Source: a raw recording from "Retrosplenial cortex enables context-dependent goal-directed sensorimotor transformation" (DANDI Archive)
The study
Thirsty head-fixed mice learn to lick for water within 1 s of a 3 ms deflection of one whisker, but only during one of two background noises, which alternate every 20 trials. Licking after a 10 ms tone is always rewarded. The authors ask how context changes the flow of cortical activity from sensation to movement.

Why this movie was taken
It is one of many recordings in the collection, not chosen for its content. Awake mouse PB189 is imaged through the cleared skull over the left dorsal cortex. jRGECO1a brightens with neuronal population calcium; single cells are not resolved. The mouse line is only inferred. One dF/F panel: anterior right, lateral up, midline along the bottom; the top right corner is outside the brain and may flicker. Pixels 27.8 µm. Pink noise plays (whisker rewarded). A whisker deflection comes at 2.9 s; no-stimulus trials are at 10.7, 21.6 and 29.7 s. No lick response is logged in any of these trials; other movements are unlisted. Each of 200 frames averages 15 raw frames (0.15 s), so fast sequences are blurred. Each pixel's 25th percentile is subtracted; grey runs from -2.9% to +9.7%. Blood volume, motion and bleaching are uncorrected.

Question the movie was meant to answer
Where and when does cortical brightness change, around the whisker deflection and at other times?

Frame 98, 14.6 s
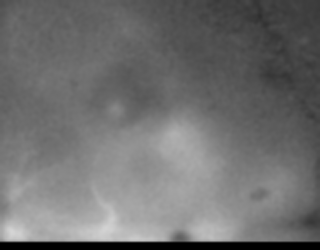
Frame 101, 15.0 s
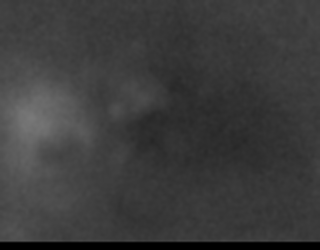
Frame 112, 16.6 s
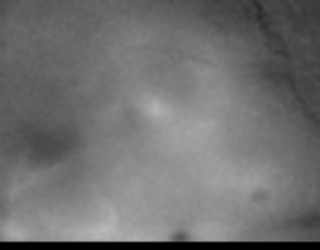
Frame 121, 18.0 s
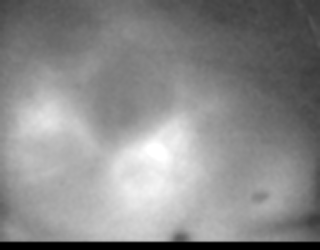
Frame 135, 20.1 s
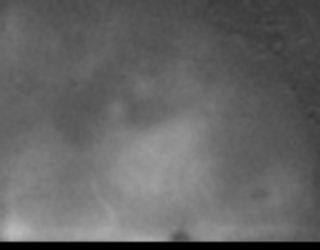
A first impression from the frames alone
A column-sized barrel focus returns at one fixed site without touch while the rest of the oval lags. Frames: the same compact spot stands out at 14.6, 18.8, 20.1, 20.4, 20.7 and 21.3 s, and faintly at 29.9 s, inside an oval that otherwise stays low. A second spot appears just medial to it at 20.4-20.7 s, and a different streak at 21.6 s. Notes place the 3.0 s touch focus at the same site. Inference: the spot may be the column of the stimulated whisker. If that whisker carries a stimulation particle or is one of few left, its own movement during body movement could give unusually strong feedback. Alternatives are replay-like local firing, training-induced gain in that column, or uneven indicator expression.

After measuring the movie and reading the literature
Brain patch of one whisker flickers without touch
In two of three mice that had all but one whisker trimmed, the small patch of cortex that responds when that whisker is flicked also brightened repeatedly when no flick was logged, more often than nearly all of the surrounding whisker area; why it does so, including whether the mouse was moving the whisker, could not be tested here.

Each whisker of a mouse has its own patch, a barrel column, in the whisker field of cortex. A compact spot lit up in the posterior part of that field after a deflection at 2.9 s. The first reader saw what seemed the same spot return without any logged stimulus.

The cause cannot be tested here: no whisker trace, no session before trimming or training. What follows is about place and recurrence.

Place is secure. All seven listed later times show a peak within about 2 px of the touch focus, and the spot is about 0.36 mm across, column-sized. Recurrence is secure in this movie. With the local surround regressed out, the site exceeds 0.4% in 35 of 196 non-deflection frames; none of 172 other oval sites and none of 878 sites across cortex does as much, in either half. The number of separate events is less special at lower thresholds, and over half of the unregressed frames come from two long runs. 'Lags' holds only as dimmer: clear at four listed times, slight at two, and reversed in two other frames.

In other movies the result is mixed. The same mouse repeats it clearly in one session and weakly in the laser session. PB175 shows it, less strongly after regression. PB177 does not (31 of 169 oval sites match it). One tdTomato mouse shows none. So 2 of 3 calcium mice.

Methods say that all whiskers except C2 were trimmed and that C2 carried a metal particle, as the first reader guessed. The C2 column is therefore the natural identity (inference, strong). Feedback from moving this single loaded whisker is the leading cause (inference, below even odds). Unregressed event frames prefer cortex-wide active periods in the main movie (35 of 42) and PB175 (29 of 35). The preference is not significant in this mouse's other two sessions, is reversed in PB177, and disappears everywhere once the surround is regressed out. Spared-column gain, local generation and unlogged contact remain open. A fixed optical multiplier fits poorly, because the spot's excess is 0.56% on a 3.6% surge but 0.85% on 1.2%. Frame averaging and percentile subtraction cannot make one site recur, but they hide timing.

The nearest paper opened shows C2-column neurons depolarising at free-whisking onset in mice with only C2 left (PMC10263341); another ties such activity to thalamic input (PMC10860602). The passages read of the source do not report these events. What is left as new is modest: a count showing one spared-whisker column to be the most recurrent focus of its field, in some mice.

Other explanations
1. Spared- or trained-column gain (plasticity amplifying any input), about 20%, and compatible with feedback. For: one whisker spared and trained. Against: not seen in PB177. Needs a pre-trimming session: not available.

2. Locally generated, including replay-like, activity: about 20%. For: events independent of the surround are not tied to active periods in any of 5 movies. Against: no matched wS1-wS2 pattern stands out. Replay proper is untested.

3. Unlogged contact of the whisker with spout, paw or coil: about 7%. Needs video.

4. Uneven indicator or baseline, giving a fixed multiplier: about 5%. For: fixed place, r 0.64 with surround. Against: unequal ratios across surges and survival after regression.

5. Blood, motion or stray light: about 3%. Against: 0 of 192 frames in one tdTomato mouse; compact, sub-second. No haemodynamic correction was possible here.

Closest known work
Nearest, opened in passages: PMC10263341. Same column and condition (all whiskers but C2 trimmed, head-fixed, awake): C2-column excitatory, PV and VIP neurons depolarise at the onset of free whisking without touch. Differs: single-cell membrane recordings, no neighbouring barrels, no particle mentioned in the passages. Left as new: a mesoscale count showing that this column is the most recurrent focus of the oval without logged touch.

PMC10860602 (passages): only C2 whiskers left; whisking activity depends on thalamic and wS2 input, reafference proposed for phase tuning. No mesoscale map.

PMC7026117 (passages): spontaneous sensory motifs in barrel and limb cortex, described as resembling sensory-evoked activity; regional voltage-dye scale.

PMC8285666 (passages): C2-only widefield, focal evoked wS1/wS2; the passages read were stimulus-locked.

PMC9605983, PMC13346651: abstracts only.

PMC13313688 is the source. Ten searches; non-open classics on C2 whisking not checked.

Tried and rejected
Display and excerpting: under 0.1% of pixels saturate. Each pixel's 25th percentile is subtracted, but my counts use each site's own median, so that offset cannot create the ranking. Averaging 15 frames blurs timing but cannot make a focus at a repeated place; it prevents ordering spot against surge. There is no projection. dF/F could magnify a dim-baseline patch: unequal ratios argue against, raw baseline was not available. The clip is 3,000 of 258,998 frames, so the rate may not be typical.

Selection: 0.4% was chosen after viewing; thresholds 0.2-0.6%, halves and 878 cortex sites were then tested. Grid sites overlap and are not independent.

Movement link: main-movie association lost after surround regression. S1-S2 replay map: r 0.34 at (84,76) and 0.50 at (83,71), but equal values occur elsewhere and along vessels, not claimed. PB177: negative.

